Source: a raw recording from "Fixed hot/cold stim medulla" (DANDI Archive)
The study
Two-photon calcium imaging in live larval zebrafish while the water flowing past them is warmed and cooled, to ask how neurons of the medulla (hindbrain) represent hot and cold. Optical planes were recorded one after another, each during its own run of the same roughly 18 min temperature sequence.

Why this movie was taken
It is one plane (index 18) of many, from fish 62, 5 days post fertilisation, nac -/-; Elavl3-H2B:GCaMP6s; it was not chosen for what it shows and may be uneventful. The indicator sits in neuronal nuclei; each spot is a nucleus, brighter when its neuron is active. One grey panel, aimed at the medulla but possibly including neighbouring regions; no structure is labelled, and orientation may be rotated or mirrored. Pixels 0.893 µm; 171 frames, 6.3 s each (15 raw frames averaged), 0-1068 s. Approximate temperature (°C): 24.5 to 40 s; 20.4 by 84 s; 23.7 by 113 s; 28.1 by 174 s; 31.0 by 226 s, held to 315 s; 20.5 by 425 s; 19.0 by 504 s; 23.9 by 556 s; 29.9 by 670 s, held to 738 s; 25.7 by 823 s; 20.5 by 931 s; 19.4 by 979 s; 26.2 by 1019 s; 25.3 by 1057 s; 26.6 at end. Averaging and 1.3 px smoothing hide fast events; speckle is photon noise; focal drift, motion and bleaching are uncorrected.

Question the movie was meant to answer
Does nuclear fluorescence in this plane change with water temperature, and if so where and when?

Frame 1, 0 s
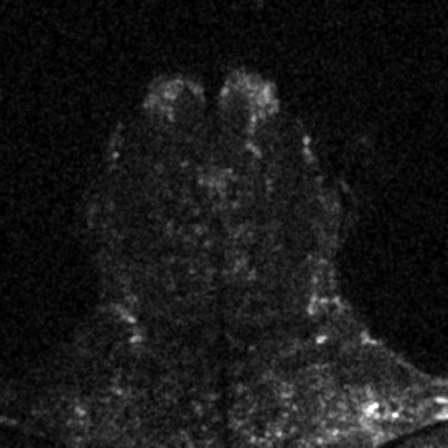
A larval zebrafish senses water temperature through sensory endings in the skin, mainly of trigeminal and other somatosensory neurons, and work on other larvae shows that hindbrain circuits turn this input into signals for heat, cold or temperature change that shape swimming. Here Elavl3 drives GCaMP6s in neuronal nuclei. When a neuron fires, calcium enters its nucleus and the indicator brightens, lagging and smoothing the spikes. The coming sequence of three coolings and two hot phases can test whether a response repeats, and whether it follows the temperature itself, its direction of change or simply time.

At about 24.5 °C the tissue is at baseline. The plane probably cuts the hindbrain lengthwise, with the narrow end caudal and the wide end rostral: in other planes of the same fish the narrow end tapers into midline fibre tracts like those entering the spinal cord, and the wide end meets a transverse border, probably that of the cerebellum or midbrain. Nuclei crowd most brightly in paired lobes flanking the midline at the caudal end, wrapped around darker cores that are probably neuropil, where fibres lack labelled nuclei. Between them and the wide end, nuclei are dim and sparse, with a faint midline cluster. One side of the wide end is brighter, perhaps because the plane is tilted. A few intense spots, some along the tissue edge, could be active or highly expressing neurons, or autofluorescent cells. Exact nuclei cannot be named, and one frame cannot separate resting activity from expression level.

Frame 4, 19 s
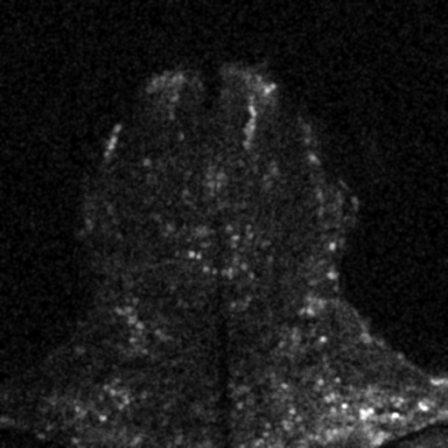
The tissue is still at about 24.5 °C, so nothing here can be a response to a temperature step, and most of the change is better explained by the optical plane settling at a slightly different depth than by neurons firing. Different layers of cells come into view together: the paired lobes lose much of their crowded nuclear rim, a streak beside one dark core lengthens, and the lateral margins are redrawn. The shift unfolds mainly over the first 13 s, and the new layout then holds.

Compact nuclei now stand out in a loose arc crossing the midline, along one lateral edge and on both sides of the wide end. They persist once visible, as nuclei newly in focus would. Some may also be spontaneously active, but the concurrent shift hides that. The continuous streaks are too long to be single nuclei; they may be rows of cells or autofluorescent tissue. The first frame is therefore a poor baseline, and 13 to 40 s is safer.

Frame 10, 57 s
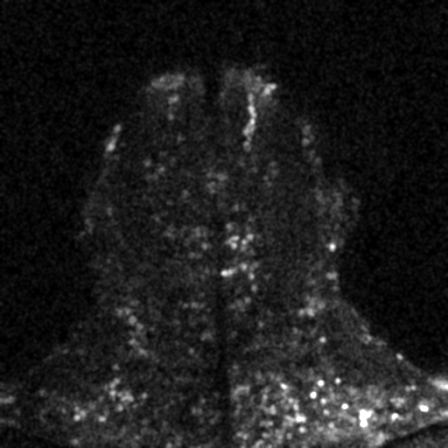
Neurons on one side of the midline become more active as the water starts to cool, while a few on the opposite side fall quiet. Between 38 and 44 s the pair of nuclei that led the arc fades, and a cluster across the midline brightens and stays bright to 57 s. In the wide, rostral end, neurons brighten on both sides as the water drops from 24.5 to 23 °C. The brighter side gains about a quarter of its signal between 38 and 57 s, mostly in scattered distinct nuclei, and the other side somewhat less.

The streak and a bright lateral nucleus hold steady, so calcium changes explain this better than refocusing, though slight drift remains possible and the wide end was already creeping upward before cooling. The faded pair was therefore probably active earlier, not merely newly in focus as I suggested.

Cooling may drive the rise, but the swap of midline sides also resembles the spontaneous left-right alternation of turning circuits in the anterior hindbrain of other larvae [PMC4841782]. A midline nucleus that flared at 31 s, before cooling, shows that activity also varies without a temperature step. Repetition at the second cooling would help decide.

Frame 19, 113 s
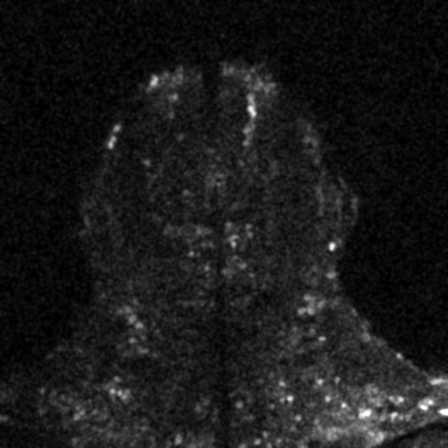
Hindbrain neurons reach a shared peak of activity while the water is still cooling, then quieten before and around the cold trough, which fits a signal for falling temperature, or an adapting one, better than steady reporting of cold. At 69 s, near 22 °C, both sides of the wide, rostral end stand about 50% above their level before cooling, and nuclei on both sides of the midline are bright together. By 88 s, still at about 21 °C, much of this signal has gone, and by 94 to 113 s the wide end is back at its baseline as the water warms. Beside the midline the decline is uneven: the nucleus closest to it is dim at 88 s, partly recovers at 101 s and is faint by 113 s.

The joint activity of both midline sides at 69 to 75 s weakens my left-right alternation idea. Lateral clusters beside the fading cells change little, so general bleaching is unlikely. Individual wide-end spots vanish or appear between 63 and 75 s, and the tissue edges change by 113 s, so drift probably contributes to single cells, but a rise and fall shared by both sides is harder to explain that way. With only one cooling so far, a spontaneous bout remains possible, and no clear warming-activated group has appeared.

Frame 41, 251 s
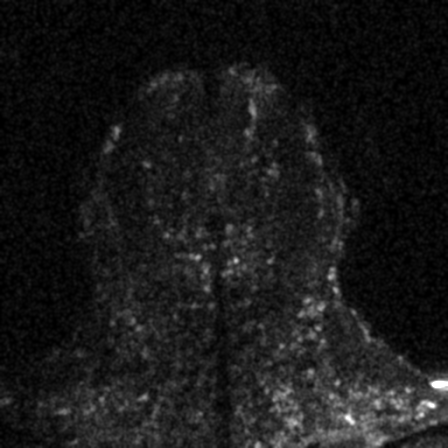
Neurons beside the midline fire at steady temperature and fall quiet when the water warms fast, while a different small group comes on during that warming. Nuclei on both sides flare from 125 to 144 s, while the water is held near 24 °C, and are dim by 157 s, soon after the climb begins at about 143 s. This weakens a pure falling-temperature reading: the region can be active with no cooling, perhaps in spontaneous or movement-related bouts, and fast warming may suppress it.

As the flare ends, a nucleus farther from the midline on the dimmer side lights up at 157 s, near 26 °C. It is strong to about 190 s, joined by a few neighbours from 163 s, and weaker to 226 s. It is the first candidate for a warming response, though only one ramp supports it.

From 245 to 251 s, with the water held near 31 °C, nuclei on both sides of the midline return and the wide end near it brightens, mainly on the brighter side. This could be a heat response or release from suppression. However, tissue margins are redrawn and the anatomical layout changes, so refocusing could contribute, and the bright lateral nucleus that I used as a steady reference has faded, so it is no longer a reliable control.

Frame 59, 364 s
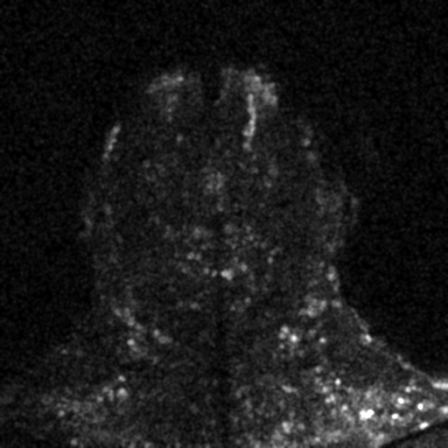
Neurons beside the midline hold the activity they gained on the hot plateau only in part. On the brighter side the signal peaks around 270 to 276 s and then weakens while the water remains near 31 °C, as an adapting response or a bout would. On the other side, a close pair of nuclei stays bright through the whole plateau and into the first 30 s of cooling, so a sustained component is possible there.

A compact group straddling the midline is clear at 327 s, strongest at 346 s and still bright at 364 s, at roughly 26 °C. Midline activity also rose at the first cooling, but this group had already flared at about 302 s, before cooling began at 315 s, so its timing gives only weak support to the falling-temperature idea. The wide, rostral end as a whole does not brighten while the water falls from 31 to 26 °C.

Paired clusters on both sides of the wide end's caudal margin stand out at 289 s, recede, and return at 364 s. Because the intense tissue-edge spot dims at both times, a recurring focal shift may explain them better than shared firing. Bright nuclei also become more distinct in the wide end's brighter side, already during the hot plateau, so cooling alone cannot explain them.

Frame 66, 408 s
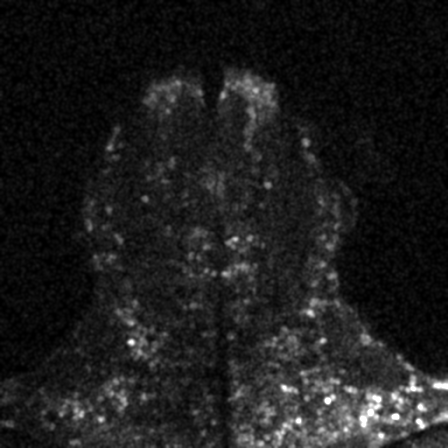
Neurons in the wide, rostral end become active again once the water falls below about 24 °C, repeating the rise of the first cooling, although the tissue is also being sampled at a changing depth. Both sides stay at baseline through the cooling from 31 to 24.4 °C, begin to brighten together at 389 s and climb steadily to 408 s, when the brighter side is about a third above its level at 383 s and the other about a quarter. An onset more than a minute into the cooling, yet at much the same temperature as before, points to a threshold rather than to cooling alone.

Between 377 and 408 s the caudal lobes regain their nuclear rims around darker cores, as in the first frame, while the streak beside one core weakens and nuclei sharpen along both lateral margins. That coordinated change fits refocusing, so individual newly visible nuclei cannot all be counted as cold-activated. The tissue may shift with temperature, a guess that would make drift mimic part of a thermal response.

Beside the midline, the compact group weakens by 377 s, then by 390 s two rows of nuclei stand out, most strongly on one side, and persist to 408 s. At the wide end's caudal margin, the cluster that was bright at 364 s loses its peaks by 377 s, before most of the new layout appears, while a neighbouring nucleus stays visible.

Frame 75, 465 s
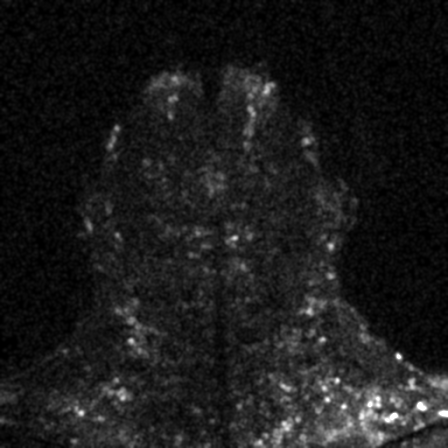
Hindbrain neurons quieten as the cooling slows sharply near 20.5 °C, much as they did around the first cold trough. Activity in the wide, rostral end peaks on both sides at 427 s, about 50% above its level before this cooling on the brighter side, then falls from 439 s although the water is still getting slightly colder. By 465 s about two thirds of the brighter side's gain is gone. This favours an adapting signal, or one for falling temperature, over steady reporting of cold.

Beside the midline, the row nearer the wide end weakens from 427 s and is down to a faint nucleus or two by 465 s, whereas the row caudal to it keeps one bright nucleus.

From about 446 s refocusing adds to the change: the streak beside one lobe core returns, spots emerge in the other core, and many wide-end nuclei near the midline fade as a tissue-edge spot sharpens. The fall began before this, so refocusing is not its only cause. The partial return toward the earlier layout, while the water is still cooling slowly, weakens my guess that tissue depth follows temperature directly, though a delayed shift remains possible.

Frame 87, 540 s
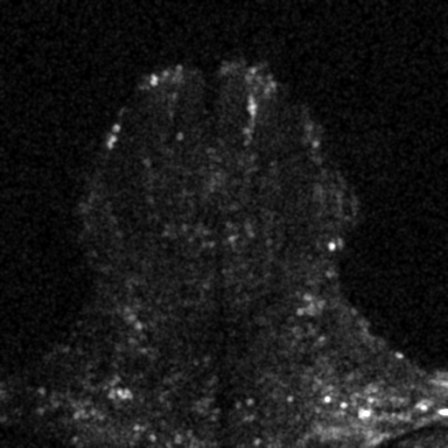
Most neurons in this plane hold fairly steady or decline slowly through the coldest water, so I see no group that switches on specifically near 19 °C. The wide, rostral end has settled to within a tenth of its level before the cooling although the water is now at its coldest, so its activity followed the act of cooling rather than cold itself. From 465 to 503 s the layout also stays almost fixed, making this one of the cleaner tests so far. The bright nucleus beside the midline persists through about 490 s, joined by neighbours, and is weaker by 540 s, at roughly 22 °C. Its persistence as cooling slows to a stop sets it apart: this cell could carry a cold signal, or simply be leaving focus as the water warms.

Refocusing becomes prominent after 515 s. Spots in one lobe core fade, nuclei sharpen along the lobe rims, and many wide-end nuclei on the brighter side disappear while others emerge closer to the midline. The lateral-edge nucleus brightens, especially by 528 to 540 s, but a neighbour emerges beside it, so a warming response is not secure. Shift and warming again overlap, which keeps temperature-linked tissue movement possible.

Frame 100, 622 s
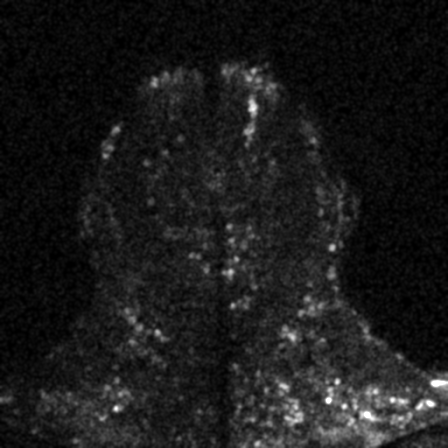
Neurons on the brighter side become active again after the warming ramp ends, while the water drifts slowly between about 24 and 25 °C. A column of nuclei beside the midline starts to brighten around 565 to 578 s and extends toward the wide, rostral end by 597 s. Wide-end nuclei on that side brighten modestly over the same period, and all persist to 622 s. Smaller clusters also emerge on both sides of the wide end's caudal margin by 597 s.

The midline region also flared near 24 °C before the first fast warming, then on both sides, so this partly repeats. Both episodes came at nearly steady temperature after a rewarming from cold, which suits a preference for moderate temperature, a rebound once warming slows, or a spontaneous bout better than a response to rapid warming or heat.

The lobe streak holds and the one-sided gain stops sharply at the midline, favouring activity. However, a tissue-edge spot sharpens at 565 s and an opposite wide-end cluster loses its layout, so tilt or refocusing probably contributes.

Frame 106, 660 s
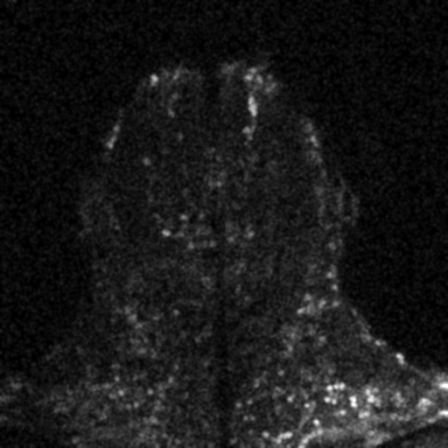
The neurons beside the midline on the brighter side lose their activity just as fast warming begins, so the column does not report heat, and rapid warming may suppress it. Their column dims between 628 and 635 s, near 25 °C, flickers back weakly at 641 s, and by 647 s, near 27 °C, only a few nuclei remain at its caudal end. A cluster at the wide end's caudal margin on that side follows a similar course. The earlier flare near 24 °C ended in the same way as the first fast climb began. A bout that happened to end here would also fit.

As the column fades, nuclei across the midline brighten: one at 647 s, then short rows at 653 s, near 27.5 °C, that persist to 660 s. The first of them is the nucleus that also lit up during the first fast warming, joined by some of the same neighbours. It stayed dark at 622 s, when the layout was much the same as in that ramp, so a brief response to warming above about 25 °C is now the best reading. Slow left-right alternation, as in the swap at 38 to 44 s, remains possible, although the rows lie farther caudal than much of the lost column.

The lobe streak and a lateral cluster hold, favouring activity at the midline. In the wide end, though, tissue edges sharpen from 647 s as nuclei nearer the midline fade, so refocusing probably contributes there.

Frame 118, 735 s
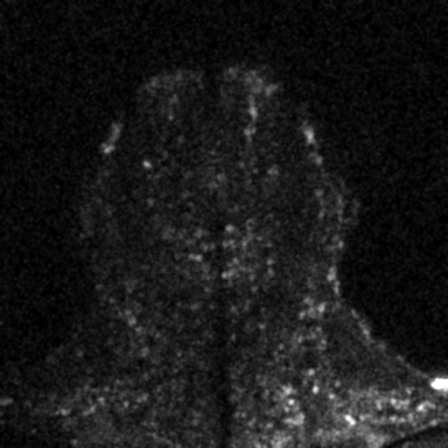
Neurons beside the midline on the brighter side become active again on the hot plateau, near 30 °C, partly repeating the possible heat response of the first plateau. The rows across the midline, bright during the ramp, are gone by 666 s, as the warming ends. One nucleus at the midline is bright by 672 s; it gains a neighbour by 685 s, and by 710 s a column extends toward the wide end and persists to 735 s. A weaker group is also visible on the opposite side at 735 s.

This side was also active at 24 to 25 °C and then dimmed as fast warming began, as it did before the first plateau. Its return once the temperature is held therefore suggests suppression during rapid warming, followed by recovery or by bouts promoted by warmth, rather than a steady heat signal. The overlap of the two sides at the end shows that they do not alternate strictly.

In the wide end, distinct lateral nuclei blur or vanish by 697 s as the tissue-edge spot intensifies and the lobe streak weakens. Refocusing explains that better than silencing by heat, and may alter which midline nuclei are visible.

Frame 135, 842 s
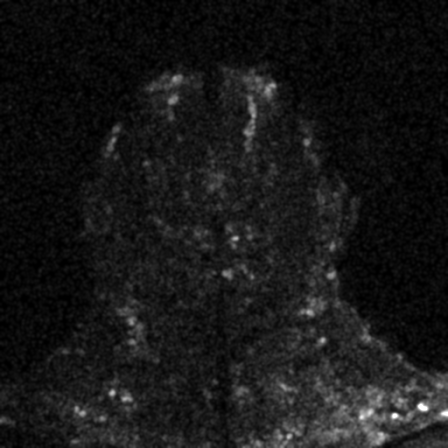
Neurons beside the midline narrow their activity as the second hot phase ends and the water cools from about 30 to 25 °C. Both sides remain active through 773 s and weaken by 792 s. From 804 s, two compact groups stand out on the brighter side, one caudal to the other, and last to 842 s while much of the surrounding column is dim. A compact midline group also marked the earlier cooling, so this is a partial repeat. However, that group was already flaring on the plateau, whereas this one takes about a minute to appear, which weakens a simple falling-temperature signal and leaves a lingering bout possible.

The wide, rostral end grows slightly dimmer through this 5 °C drop. It was also quiet while the previous cooling ran from 31 to about 24 °C, so cooling in the warm range does not seem to recruit it.

Refocusing contributes: between 773 and 804 s the tissue-edge spot dims and the lobe streak strengthens, while wide-end nuclei nearer the midline fade and clusters sharpen laterally. Similar clusters at the wide end's caudal margin appeared with a dim edge spot at 364 s, also near 26 °C during cooling. This recurrence favours temperature-linked tissue movement.

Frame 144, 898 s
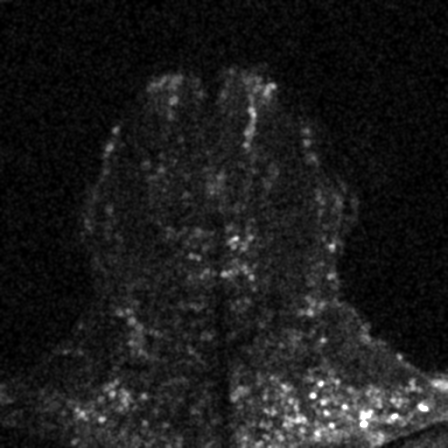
Neurons beside the midline and in the wide, rostral end become more active as the water cools again toward 23 °C, the best repeat of a cooling response so far. The rostral midline group fades by 861 s while one nucleus caudal to it persists. By 880 s that rostral row is bright, with nuclei across the midline joining it, and rows stand out to 898 s. The wide end starts to brighten on both sides between 866 and 880 s, while the water is drifting down near 24.5 °C, and rises sharply by 898 s, mainly on the brighter side, as fast cooling resumes from 879 s.

In the previous cooling the wide end also stayed quiet until the water passed about 24 °C and then brightened, and in the first it brightened from 24.5 °C. The rise therefore follows cooling into the low twenties rather than the start of cooling from heat, which suggests a threshold. Here the lobe streak and lateral clusters largely hold, favouring activity more than at 408 s. However, one tissue margin sharpens and lobe nuclei emerge slightly, so drift probably contributes. Earlier midline flares at nearly steady temperature still argue against a purely cooling-driven population there.

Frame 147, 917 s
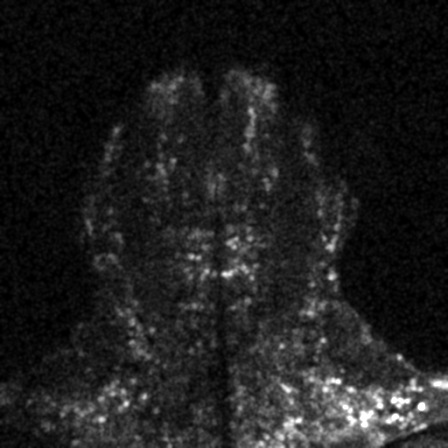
Hindbrain neurons increase their firing as the water cools from about 23 to 21.5 °C, and the activity becomes more two-sided. Both rows on the brighter side of the midline persist throughout, while more nuclei stand out across the midline by 911 s and remain at 917 s. Persistence of the same rows through a changing layout favours sustained activity, but some recruits may only be entering focus. These cells have not yet quietened, as some did near the previous cold troughs.

The wide, rostral end goes on brightening on both sides: since 898 s each has gained about a fifth, so the rise I reported there continues and the response now spans the midline. Single cells are harder to follow. Two of the brightest nuclei weaken or vanish between 905 and 917 s, an elongated neighbour appears by 905 s, and many nuclei nearer the midline fade. Meanwhile the lobes lose compact spots and look more rim-like, and both lateral margins sharpen. A similar reorganisation occurred near 22 °C at 408 s, supporting temperature-linked tissue movement. Refocusing thus changes which cells are seen, but loss of some nuclei alongside a larger overall signal favours real recruitment by cooling.

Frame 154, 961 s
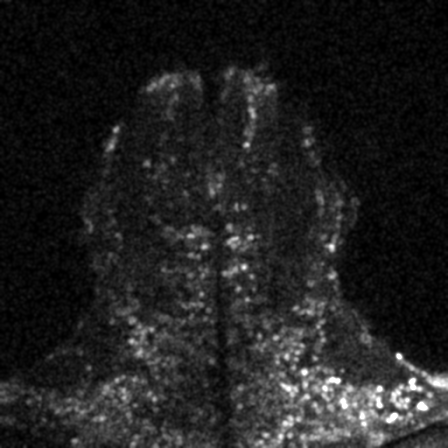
Hindbrain neurons quieten as cooling slows near 20.5 °C, then briefly recover together while the water approaches 20 °C. The wide, rostral end peaks at 923 s, near 21 °C, sags by 930 to 948 s, and by 961 s brightens past its earlier peak on both sides. The rostral row beside the midline weakens at 930 s and is reduced to a few nuclei by 942 to 949 s, but regains signal by 961 s. Across the midline, a pair and a single nucleus stand out at 942 s, just as that row is weakest, and others further caudal join by 961 s. The dip resembles the fading near both earlier cold troughs, supporting sensitivity to falling temperature that adapts. The recovery during slow cooling does not fit a simple rate signal, so a shared bout, perhaps with movement, or a cold-related component remains possible.

At 961 s many small nuclei brighten in the wide end, extending toward the midline, chiefly on the brighter side. The lobe streak, lateral-edge nuclei and caudal layout largely hold, so broad activity is likely, though the tissue edge has sharpened and a small shift may add to it.

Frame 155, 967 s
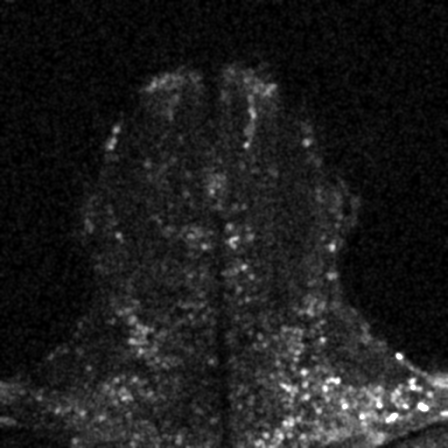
The broad activity at 961 s does not last, and it probably marks the end of a brief shared bout, since the water, near 20 °C and cooling very slowly, barely changes. Within one 6 s step the nuclei beside the midline weaken on both sides, leaving a few in each row on the brighter side, while the small wide-end nuclei nearer the midline fade together. The wide end returns to about the level it had before the burst, still well above its state before cooling.

The caudal lobes, streak and midline cluster keep their layout through the burst and its end, and the brightest lateral wide-end nuclei hold, so a large change of depth is unlikely. Nuclear GCaMP6s usually takes seconds to dim after firing stops, however, so so quick a loss may include a small movement. A short chain of nuclei at the wide end's caudal margin breaks up as a single nucleus stands out there, which fits that. A struggle or swim could give both firing and movement, a guess, since the tail was not seen.

A one-frame burst at constant temperature is weak evidence for a cold-related component.

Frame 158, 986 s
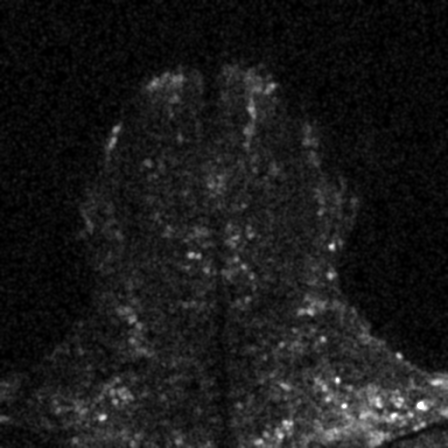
Hindbrain neurons fall quiet as the water passes its coldest point, near 19.4 °C, and starts to warm. The wide, rostral end fades on both sides from 974 s, before warming begins near 979 s, and by 986 s its brighter side is little above its level before this cooling. Both earlier cooling responses also collapsed near the cold trough, so this repeats the adapting pattern. The tissue-edge spot dims by 980 s and lateral spots weaken on both margins, so a shared loss of focus probably adds to the fall.

Beside the midline, a pair of nuclei on the less bright side emerges at 974 s and stands out by 986 s, while the bright caudal nuclei across from it dim gradually. The two lateral-edge nuclei and most of the lobe streak hold, so a slow left-right swap of activity is possible, but refocusing could also replace one set of cells with another. The pair appeared too early to be a response to warming.

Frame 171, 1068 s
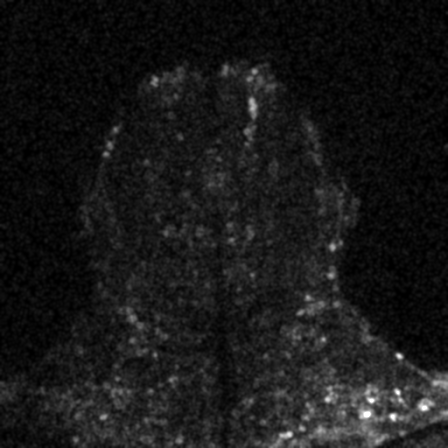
Neurons beside the midline mostly quieten during this fast rewarming, as in the earlier fast climbs, while a few cells on the dimmer side light up again. The nucleus away from the midline that marked the two earlier warming ramps brightens by 1005 to 1011 s and again at 1024 to 1030 s, when a short row joins it, including neighbours that lit up with it at 653 s. The group fades once the water stops warming near 26.5 °C. Three appearances in three fast ramps make this small group the best warming candidate, although similar tissue depth in each ramp could favour seeing the same cells.

On the brighter side one nucleus stands out at 1011 s and another near the midline at 1055 s, during a slight cooling. The column seen at 24 to 25 °C does not return, and by 1068 s only a faint row spans both sides; the bright pair of 986 s has gone. The faster ramp may have left too little time at moderate temperature, or the column may reflect spontaneous bouts.

The wide, rostral end stays near baseline. Its intense nuclei sharpen at 1011 to 1030 s, lose prominence by 1043 s and partly return at 1068 s, and the tissue-edge spot broadly follows them, so refocusing probably dominates there. The lateral-edge nuclei remain visible. The plane therefore carries a repeatable response to cooling below about 24 °C and a small candidate for warming, but no sustained heat or cold signal.

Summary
Skin sensory neurons carry water temperature to the hindbrain, where other larval work describes heat, cold and change signals that shape swimming. Nuclear GCaMP6s reports this firing slowly. Here the wide end, probably rostral hindbrain, brightened on both sides in every cooling once the water fell below about 24 °C, peaking at 69, 427 and 923 s. It faded as cooling slowed or ended, while the water was still near 20 °C. A one-frame burst at 961 s, with little temperature change, looked like a shared bout. Rows beside the midline joined the coolings but also fired at nearly steady temperature (125 to 144 s and 565 to 622 s, near 24 to 25 °C) and on the hot plateaus (245 to 345 s and 710 to 773 s). They fell quiet when fast warming began, at about 150, 635 and 990 s. A few other cells on the dimmer side lit up during those ramps. Tissue depth shifted throughout and blurs single-cell claims.

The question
Yes, fluorescence changes with temperature, most securely in the rostral end during cooling. The brighter side rose by about 50, 50 and 95% in the three coolings, and the other side by about 45 to 80%. The rise began near 24 °C each time. Cooling from 31 to 24.4 °C, or from 30 to 25 °C, did not evoke it, and it had largely decayed by 480 to 505 s at 19 °C, so neither current temperature nor the indicator's own temperature dependence explains it. Refocusing is unlikely to be the main cause: frames at 69 s share much of their caudal layout with frames at 842 s, yet the rostral end is far brighter, and three other planes of this fish and two of another show rises at the same phases of their own runs. Single cells are less certain. About 21 of 135 rostral nuclei rose in all three coolings and 6 fell. Warming responses are limited to a few cells, and no sustained hot or cold signal is secure.

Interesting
1. The rostral signal needs cooling into the low twenties and then adapts. It may combine a temperature threshold with a rate, or accompany movements that cooling provokes. Confidence in the response is high, in its cause low. Cool at different rates from different starting points, and record the tail.

2. The same small group on the dimmer side lit up in three fast ramps (157 to 200, 647 to 660 and 1005 to 1030 s), while the larger midline population dimmed. This could be a warming signal with suppression elsewhere. Confidence is moderate to low, because tissue depth was similar in each ramp. Use volumetric imaging with a calcium-insensitive nuclear marker to separate activity from movement.

3. Midline activity sometimes swapped sides (38 to 44 and 647 to 660 s), but overall the two sides rose and fell together, so slow left-right alternation is at most occasional here. In other larvae turning circuits alternate faster as water warms, and turn direction flips at about 0.1 to 0.6 per second [PMC10171858], which 6 s averages would largely blur. Record faster, at constant temperatures.

